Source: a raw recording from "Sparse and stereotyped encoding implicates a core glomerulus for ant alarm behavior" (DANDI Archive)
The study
The authors image the antennal lobe, the brain's first smell centre, of living clonal raider ants (Ooceraea biroi) while giving alarm pheromones, general odorants or paraffin oil (negative control). The collection was made to ask how alarm pheromones are represented across glomeruli and how alike this is between individuals.

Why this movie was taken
It is an alarm pheromone trial, 48% 4-methyl-3-hexanol, given from 2.3 to 7.3 s. The worker (97-104 days into adulthood) expresses GCaMP6s in olfactory sensory neurons (ObirOrco-QF2, 15xQUAS-GCaMP6s; ie1-DsRed); their axons brighten as calcium rises. Two-photon, right antennal lobe; up is lateral, right is anterior, but the picture may be rotated or mirrored. Left panel: fluorescence, dim planes brightened. Right panel: largest dF/F among planes over the first two volumes, black (0% or less) to white (+263%); falls are not shown, and movement or depth drift can cause speckle, patches or bright edges. Maximum projection of 8 of 33 planes, 15 µm apart (35-140 µm deep), so depth is lost; sideways shifts corrected, bleaching not. 40 volumes, about 1.2 s apart, 0-47.18 s; 0.385 µm per pixel.

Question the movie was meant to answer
Does fluorescence in the antennal lobe change around the odour, and if so where, when and for how long?

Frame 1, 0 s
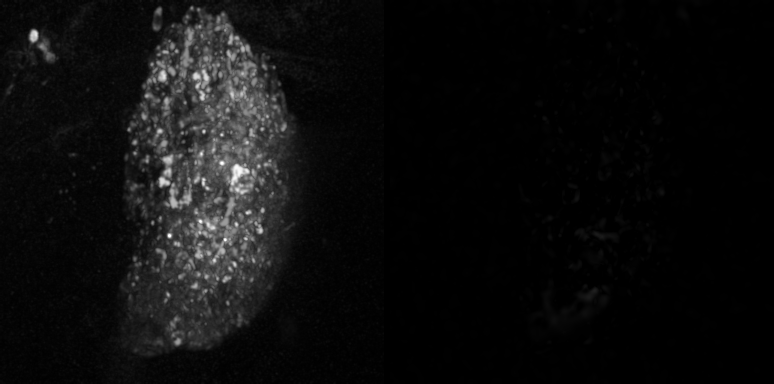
The olfactory sensory neurons are at rest, before odour is given, and their axon terminals outline the ant's right antennal lobe. Each neuron's dendrite lies in an antennal sensillum, where an odorant receptor paired with Orco forms an odour-gated cation channel. Its spikes travel down the antennal nerve and open presynaptic calcium channels. From other work, neurons sharing a receptor generally converge on one glomerulus, and this ant has about 500 glomeruli [PMC11265976], where the axons drive projection neurons and local interneurons. GCaMP6s sits only in the Orco-positive sensory axons, so it reports input to the lobe rather than output from it.

The pheromone, 4-methyl-3-hexanol, is given from 2.3 s, testing whether an alarm signal engages a few dedicated glomeruli or many. Resting fluorescence fills the elongated lobe, with bright grains and strands that are probably dense axon terminals and bundles; brightness here partly reflects expression and axon density, so it does not by itself mean activity. The dF/F map is nearly black, as expected for a volume that helps define its own baseline. The faint patches toward the presumed medial end precede the odour, so they may be spontaneous calcium fluctuation or slight tissue movement, and set the noise level against which a response must stand out.

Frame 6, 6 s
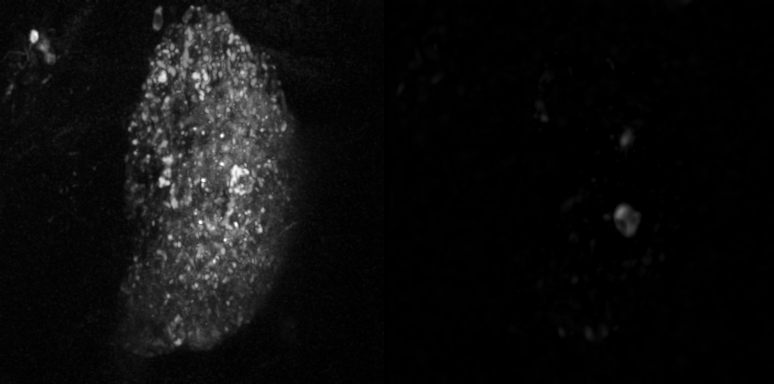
A small set of sensory axon terminals is now taking in calcium, probably because 4-methyl-3-hexanol has opened receptor-Orco channels on their dendrites and spikes have reached the lobe. In the dF/F map, one compact, rounded domain lights up in the presumed anterior half, just medial to the brightest resting cluster, with a smaller domain lateral to that cluster. Their size and sharp borders suggest single glomeruli, while most of the lobe stays dark, so input looks sparse so far. The resting image barely changes there, probably because brighter planes hide a dim responding one in the projection.

Both domains are absent at 5 s, though the odour opened at 2.3 s; odour travel to the antenna may explain much of the lag. The lobe-wide speckle at 2-4 s is more likely depth drift than calcium, since an axon strand beside the bright cluster faded and returned with it. Fainter spots at the medial and lateral ends remain uncertain, and later volumes must show whether the two domains persist.

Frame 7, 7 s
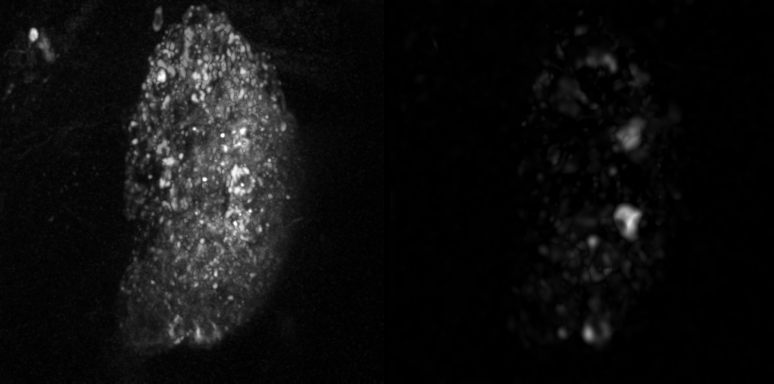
The pheromone is still on, and its input to the lobe is growing: calcium keeps rising in the terminals that responded first, and more of them join. The domain medial to the bright resting cluster has become the strongest in the dF/F map, while the one lateral to that cluster has both brightened and widened. Both now also show as brighter terminals in the fluorescence itself, which supports calcium entry. Continued spiking, rising odour at the antenna and GCaMP6s's slow kinetics could all contribute to this build-up.

At the medial end, the faint spots seen at 6 s have strengthened into a compact pair beside a smaller spot, probably one or more additional glomeruli. A fainter arc near the lateral end is less certain. Weak speckle has returned across the lobe as many resting grains change, so depth drift probably explains much of it and may have altered the domains' outlines. The strong input still looks confined to a few glomeruli.

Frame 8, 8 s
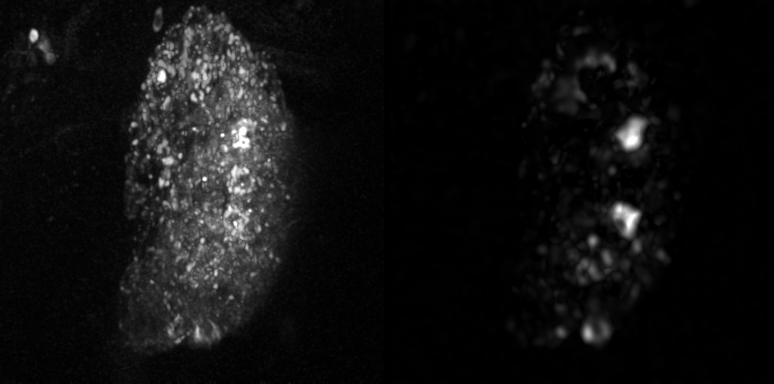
Calcium in the sensory terminals is still climbing although the odour closed at 7.3 s, so input to the lobe outlasts the valve, probably through the same delivery lag that delayed onset, residual odour and GCaMP6s's slow decay. The lateral of the two main domains rose fastest over this interval, its mean signal more than doubling. It now matches the medial one in the dF/F map, and its terminals rank among the brightest in the lobe's fluorescence. The medial domain gained less, so these presumed glomeruli follow different time courses, perhaps because their receptors differ in sensitivity, although the map is near its ceiling in both.

The medial-end pair also grew, by roughly a third, and its terminals brightened in the fluorescence, which fits a third, weaker glomerulus following the same rise. Between it and the medial domain, a loose group of small spots has doubled in strength, either weaker recruitment of further glomeruli or depth drift. The arc near the lateral end strengthened a little but occupies the same place as patches seen at 2-4 s, before any response, so drift explains it better. Strong input remains confined to a few sites.

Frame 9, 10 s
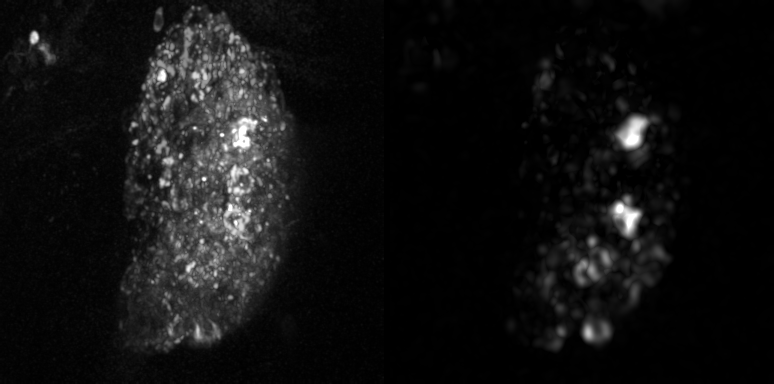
Calcium stays high in the terminals of both main domains more than 2 s after the valve closed, so the sensory input has reached a plateau rather than begun to decay. The lateral domain has brightened slightly and kept its shape. In the medial one, the spot on its posterior-lateral edge has strengthened, and a small neighbour has appeared lateral to it. Lingering odour at the antenna, continued spiking and slow calcium clearance could all sustain this, and the near-ceiling map may hide further growth.

The loose group between the medial domain and the medial end has strengthened again in the same places, now as small curved bands. That repeatability favours weaker, slower recruitment of further glomeruli, and in honeybees sensory axons do fill mainly the glomerular rim. Diffuse speckle also spread through the medial half, so some drift remains likely. The medial-end site persists. The arc near the lateral end has gone, so it was probably drift rather than sustained input.

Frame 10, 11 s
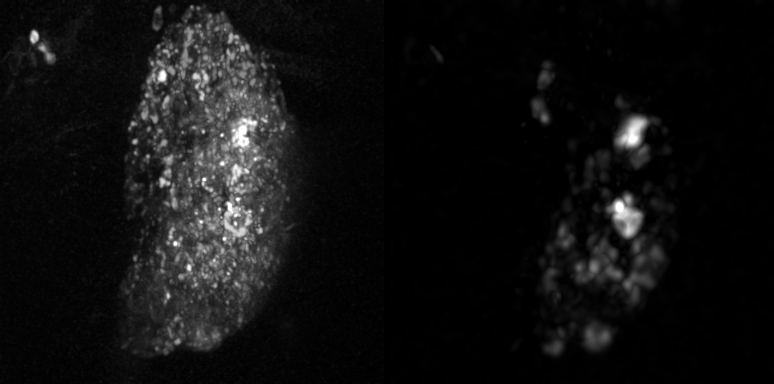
Nearly 4 s after the valve closed, calcium is still high in the terminals of both main domains, and their change in shape is better explained by depth than by clearance. The resting grains have returned close to their pattern at 5-6 s, so the lobe has probably moved back toward its pre-response depth. In the dF/F map the lateral domain is only slightly dimmer. The medial domain keeps its intense posterior-lateral spot, but its body is now dimmer and rounder, and in the fluorescence its terminals form a ring about 10 µm across around a darker core. This resembles a glomerulus whose sensory axons fill mainly the rim, as in honeybees [PMC3807565].

This volume is a useful test, because the depth now better matches the baseline and drift should contribute less. The arc near the lateral end stays absent. The medial-end pair has dropped by a third with its strands but remains clearly raised, and the curved bands have broadened into patches while keeping their average strength. Both sites therefore probably carry real, weaker input, although their outlines change with depth. The faint spots along the posterior-lateral edge are also still raised, and are less certain. The two main domains remain by far the strongest.

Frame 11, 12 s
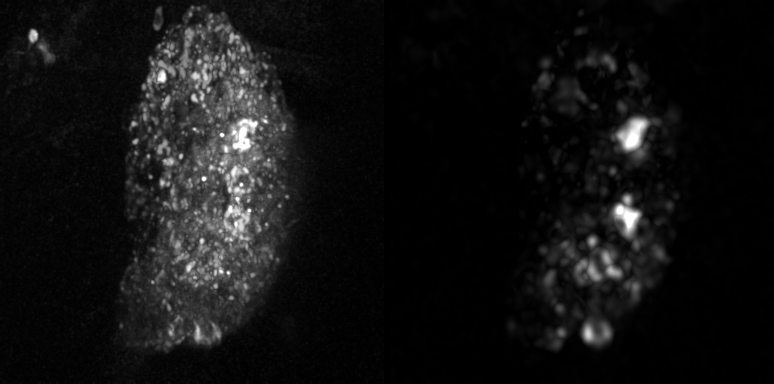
Calcium remains high in the sensory terminals of both main domains nearly 5 s after the valve closed, so this input is still not decaying. The lateral domain is as strong as before or slightly stronger, and the body of the medial one has brightened again beside its persistent posterior-lateral spot. The bright strands at the medial end have also reappeared in the fluorescence as resting grains changed across the lobe, so the dip at 11 s was probably a depth shift.

With the strands, the medial-end pair has returned as two sides of a ring, perhaps one glomerulus with axons along its rim, and it is now at its strongest so far, with a peak near +200%. The curved bands between it and the medial domain are sharp again and also stronger than before the dip. Their sharpness changes with depth, but because they stayed raised through the shift, weak recruitment of further glomeruli is now the likelier reading. The patches toward the lateral end vanished at 11 s and came back with the depth change, so they are probably drift.

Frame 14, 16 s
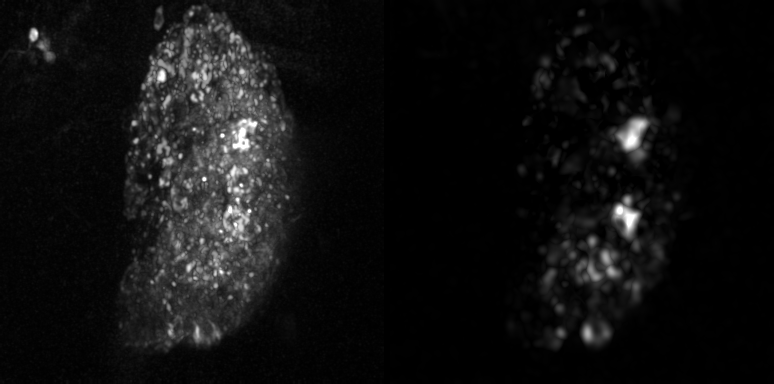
Calcium is probably beginning to clear from the sensory terminals of the lateral domain, while the medial one still nearly holds its plateau almost 9 s after the valve closed. In the dF/F map the lateral domain keeps its outline, but its brightest core has shrunk step by step since 12 s. The medial domain and its posterior-lateral spot have fallen only slightly, though the map's ceiling could hide more. Because the decline is gradual and the resting grains are steady over these volumes, falling calcium explains it better than the abrupt depth shift seen at 11 s, although bleaching could add a little. A decline this slow probably reflects lingering odour or continued firing, as GCaMP6s alone usually decays within a few seconds.

The curved bands have kept their positions and most of their strength for several volumes at steady depth, in line with weak, sustained recruitment there. The medial-end ring persists but has lost nearly a third of its signal, proportionally more than the two main domains, so its terminals may be clearing calcium sooner. The lateral-end patches are fading, and remain doubtful as input.

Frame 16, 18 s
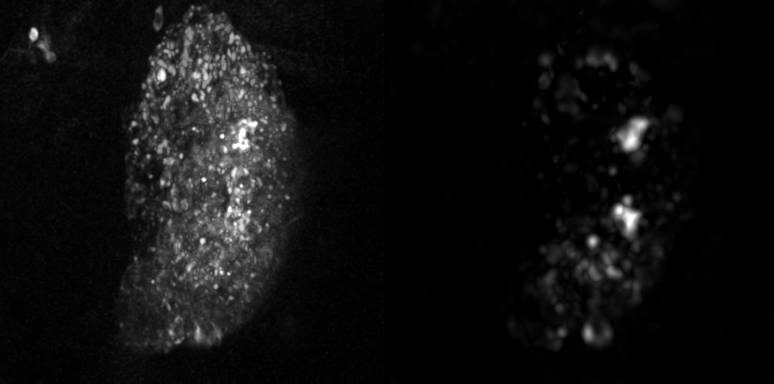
Calcium is still elevated in the sensory terminals of both main domains nearly 11 s after the valve closed, and it is clearing slowly. In the dF/F map the lateral domain dims a little further within an unchanged outline, in line with the decline noted at 16 s. The medial domain's body and its posterior-lateral spot have barely changed and stay near the map's ceiling, so they give no sign yet of separate time courses.

The lobe stays close to one depth through this interval, since most resting grains keep their pattern, so the lateral domain's slow fall is probably real clearance. The medial-end ring also dims a little more. The curved bands blur slightly and weaken, which fits slow clearance with a little movement. A compact spot on their lateral edge brightens in both panels between 17 and 18 s, but the same spot was present at 2-4 s, before any response, and again at 12-15 s. It is therefore probably a bright resting terminal that moves in and out of the imaged slice, not a newly active one. The patches at the lateral end strengthen at the same moment, which fits the same small movement.

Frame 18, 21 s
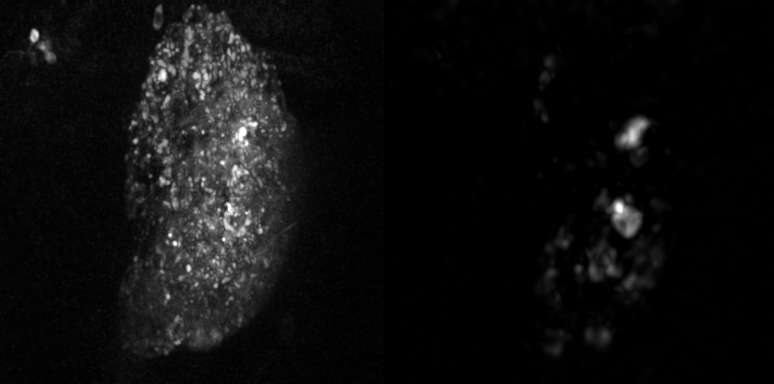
Calcium remains elevated in the sensory terminals of both main domains more than 13 s after the valve closed, although the lobe has probably shifted in depth again. Nearly everything held steady until 19 s. By 21 s, resting grains had changed across the lobe, the medial-end strands had faded, and the medial domain's body had turned dimmer and rounder, much as at 11 s. That abrupt drop fits a new optical slice better than sudden calcium clearance. Its terminals again form a ring around a darker core, which supports the rim-innervated glomerulus reading.

The resting grains now match 11 s well, so the two volumes can be compared. Against 11 s, the lateral domain and the medial body are each down by about a third, which is real evidence of slow clearance. The posterior-lateral spot has fallen much less, although the map's ceiling hid its height at 11 s. The compact spot beside the curved bands and most lateral-end patches vanished together, which favours drift. The bands and medial-end pair stay weakly raised, so they still look like weak input, now fading.

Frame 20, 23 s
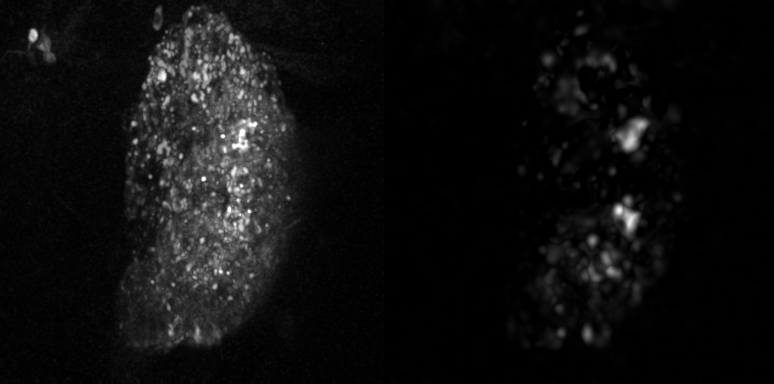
Calcium is still raised in the sensory terminals of both main domains nearly 16 s after the valve closed, and it is clearing slowly while the lobe moves back toward the depth it held at 12-19 s. The medial domain's body changes over two volumes from a dim rounded ring to a brighter wedge on its anterior side, while its posterior-lateral spot dims and the small neighbour lateral to that spot returns. A partial rebound fits a return toward the earlier optical slice better than renewed sensory firing, and supports reading the 21 s drop as largely optical. Compared with 19 s, at similar depth, the lateral domain is about a fifth weaker and the medial body about a seventh, so calcium has fallen over those 4 s.

The medial-end strands reappear too, and one side of the medial-end pair sharpens with them, though the pair is well below its 19 s strength. Weak patches spread across the lobe, including its lateral end, as resting grains change everywhere. Broad late recruitment of sensory neurons is possible, but drift is likelier, because the same patches were there at 19 s and vanished at 21 s. The two domains remain the strongest input.

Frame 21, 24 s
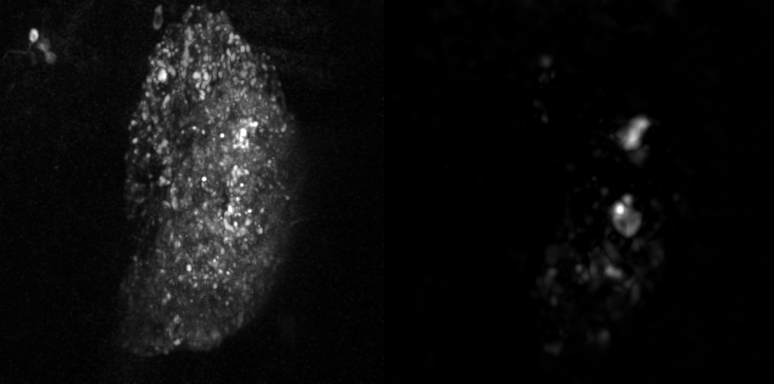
The sensory terminals of both main domains still hold raised calcium nearly 17 s after the valve closed, while most of the weaker signal has vanished within one volume. The lateral-end patches are almost gone in the dF/F map, and the curved bands and medial-end pair have faded along with the medial-end strands in the fluorescence. A loss this abrupt and widespread fits another depth shift better than calcium clearing from many terminals at once, so broad late recruitment at 23 s now looks still less likely.

The medial domain's body has gone from a bright wedge back to a dim, rounded ring with a darker core, as at 11 and 21 s, while its posterior-lateral spot has brightened. The lobe therefore seems to move back and forth between depths, perhaps with the ant's own movements. Against 21 s, at nearly the same depth, the lateral domain is slightly dimmer, the medial body about a quarter dimmer and the posterior-lateral spot almost unchanged. These terminals may therefore be clearing calcium at different rates. The curved bands keep most of their 21 s strength, and the medial-end pair has roughly halved.

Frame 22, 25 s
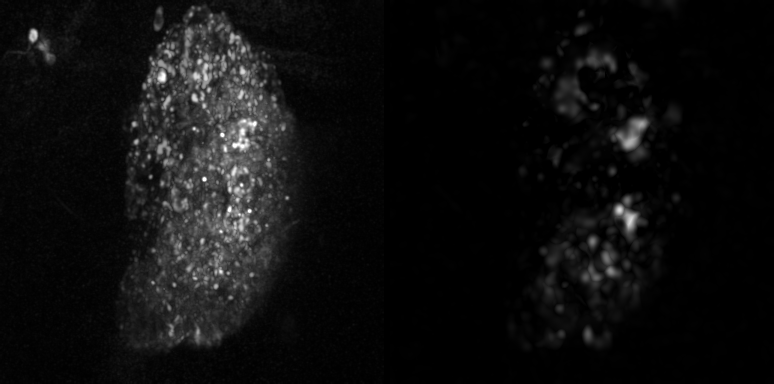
The sensory terminals of both main domains still hold raised calcium about 18 s after the valve closed, and the lobe has probably swung back in depth within one volume. The medial domain's body has turned from a dim ring into a bright wedge on its anterior side, much as at 23 s, while its posterior-lateral spot has dimmed by over a quarter. The medial-end strands return in the fluorescence along with patches in the dF/F map. This repeated pairing of wedge with strands, and ring without them, fits alternating optical slices better than bursts of sensory firing.

The broad lateral-end patches also return, as an arc around a dark gap. Synchronous late input there cannot be excluded, but their reappearance as resting grains change lobe-wide favours movement. The lateral domain has now changed too, its compact bar opening into a wider V, so movement alters its shape as well. Set against 23 s, when the lobe was at a similar depth, it is about a seventh weaker and the medial body slightly more so. That continues the slow clearance of calcium from both.

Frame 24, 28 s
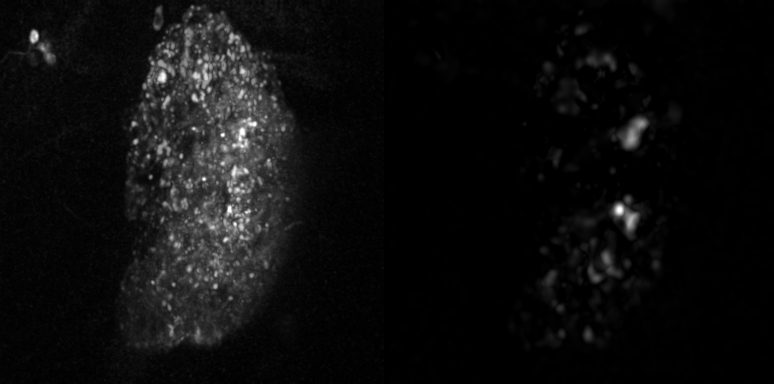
Calcium is still raised in the sensory terminals of both main domains more than 20 s after the valve closed, so this input has far outlasted the odour pulse. The posterior-lateral spot brightens over two volumes to become the strongest signal in the dF/F map, while the neighbouring medial body dims but keeps its wedge shape. The same opposite changes accompanied earlier depth shifts, so the spot and body probably lie at different depths, and renewed firing in one glomerulus is the less likely reading.

The lateral domain narrows from its V back to a compact bar and dims. Some calcium may be clearing there, but the lobe is probably also easing back in depth. The lateral-end arc fades at the same time, and many spots around the curved bands weaken or vanish. The medial-end strands stay visible this time, so the return looks partial. A few curved bands persist, leaving weak recruitment there possible but unproven.

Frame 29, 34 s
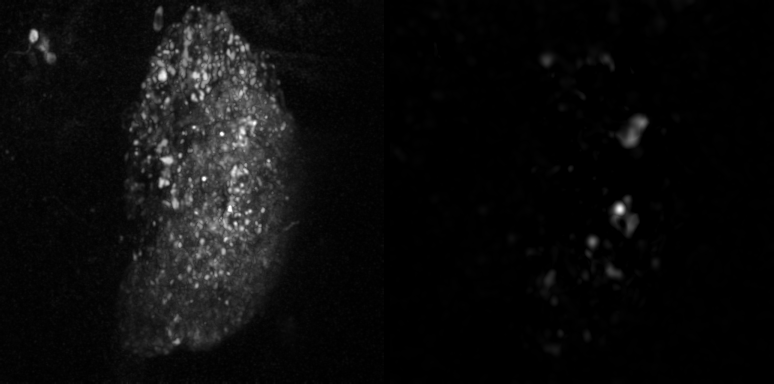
Calcium is now clearing from the sensory terminals of both main domains, though it is still raised nearly 27 s after the valve closed. The lobe looks to be at a similar depth at 28 and 33 s, with the medial body a wedge both times and many of the same weak patches. Between those times the lateral domain and medial body both lose about a third of their signal by small steps within steady outlines, while the posterior-lateral spot fades by less than a fifth. The rest of the lobe dims by about 1% over the same interval, so bleaching explains little of this, and clearance is the best reading.

At 34 s the medial body becomes a ring again as the curved bands and most lateral-end patches weaken or drop out, so the lobe has probably shifted back in depth. A compact spot posterior-medial to the ring, clear at 33 s, survives this shift. It lies exactly where the spot beside the bands came and went at 18-25 s, and where it was visible at 2-4 s before any response. Movement of one bright resting terminal through the slice is therefore likelier than late firing.

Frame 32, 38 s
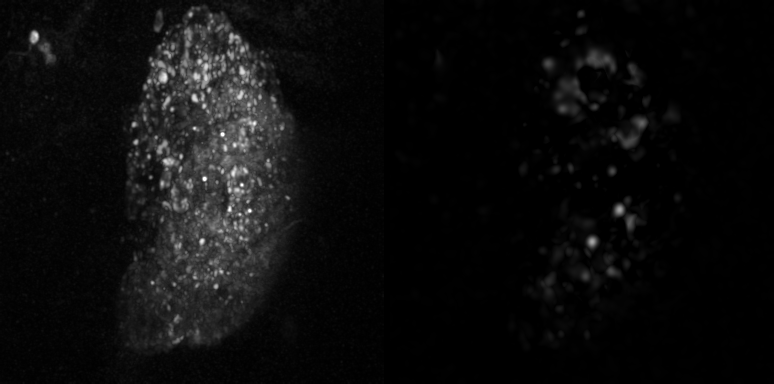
Calcium is still slowly clearing from the sensory terminals of both main domains, yet it remains above baseline about 30 s after the valve closed. The lobe probably also swings in depth: the lateral-end arc and many weak patches are prominent at 35 and 38 s but faint at 34 and 36 s. Between the two similar states, 35 and 38 s, the lateral domain loses nearly a third of its signal within its V shape, the posterior-lateral spot over a fifth and the medial body slightly less. This better-matched comparison supports clearance, although imperfect depth matching could contribute.

The compact spot posterior-medial to the medial body brightens slightly at 35 s, fades at 36 s and brightens again at 38 s, in step with the arc and opposite to the posterior-lateral spot. By 38 s it is about as bright as at 12 s, while the responding domains have lost most of their signal, so it does not share their decay. Movement of a bright resting terminal explains it better than late firing. The arc's wide return at 38 s is likewise weak evidence for new input, and the medial-end pair, strong at 12 s, is now almost gone even though the lobe is at a similar depth.

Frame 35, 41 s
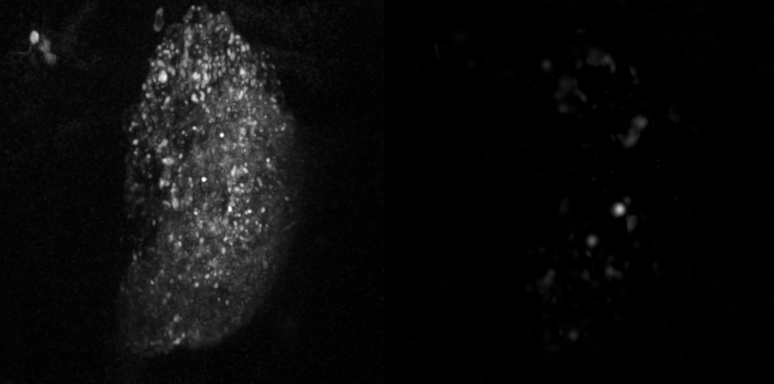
Calcium is still clearing slowly from the sensory terminals of both main domains, yet remains above baseline more than 33 s after the valve closed. From 38 to 40 s the lobe stays at a roughly similar depth, and the lateral domain and medial body dim by small steps within steady outlines. The rest of the lobe dims by only about 1% meanwhile, so this again favours clearance over bleaching.

At 41 s the lobe has probably shifted in depth. The lateral-end arc fades within one volume and most weak patches vanish, while many resting grains dim or disappear. The compact posterior-medial spot loses half its signal just as its bright grain dims in the fluorescence, so movement still explains it best. The lateral domain narrows from its V to a bar, and the medial body becomes a fainter wedge.

The posterior-lateral spot instead brightens by over a third and is now clearly the strongest signal. In the fluorescence it is a grain only 2-3 µm wide, much smaller than the roughly 10 µm ring of the medial body, so it may be a knot of terminals or entering axons rather than a whole glomerulus. It may clear calcium more slowly than its neighbours, but the rise itself comes with the shift, so this is no evidence of renewed firing.

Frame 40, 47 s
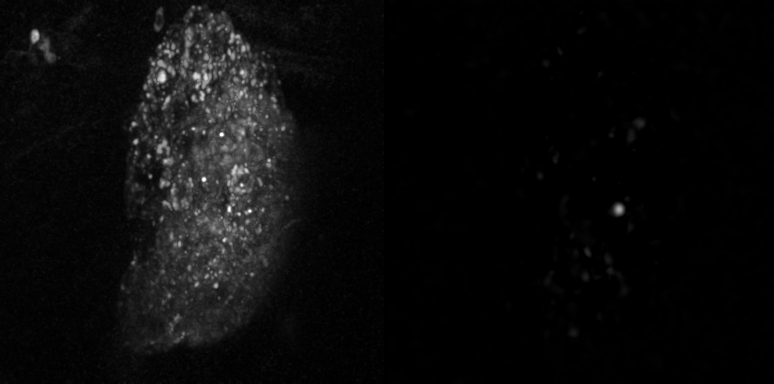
Calcium has largely cleared from the sensory terminals of the lateral domain and the medial body by the end of the recording, almost 40 s after the valve closed. The lobe probably moves in depth between 41 and 44 s, as the lateral-end arc and many weak patches return and the posterior-lateral spot dims. It then stays fairly steady until 46 s and shifts abruptly by 47 s. The arc, most patches and the posterior-medial spot vanish within that one volume, again favouring movement over late firing.

The lateral domain is now a faint remnant and the medial body is barely visible, while the posterior-lateral spot rebounds to most of its 41 s level. It has roughly halved since 11 s, when the other two were strong, so those terminals probably clear calcium more slowly, although depth still affects their brightness. The lobe as a whole has bleached or dimmed by nearly a fifth, so a little remaining calcium could be hidden elsewhere. Pheromone input therefore appears confined to a few presumed glomeruli: the two main domains and, more weakly, the medial end and the curved bands, which rose and faded with them. It appeared by 6 s, plateaued from about 8 s and declined over tens of seconds.

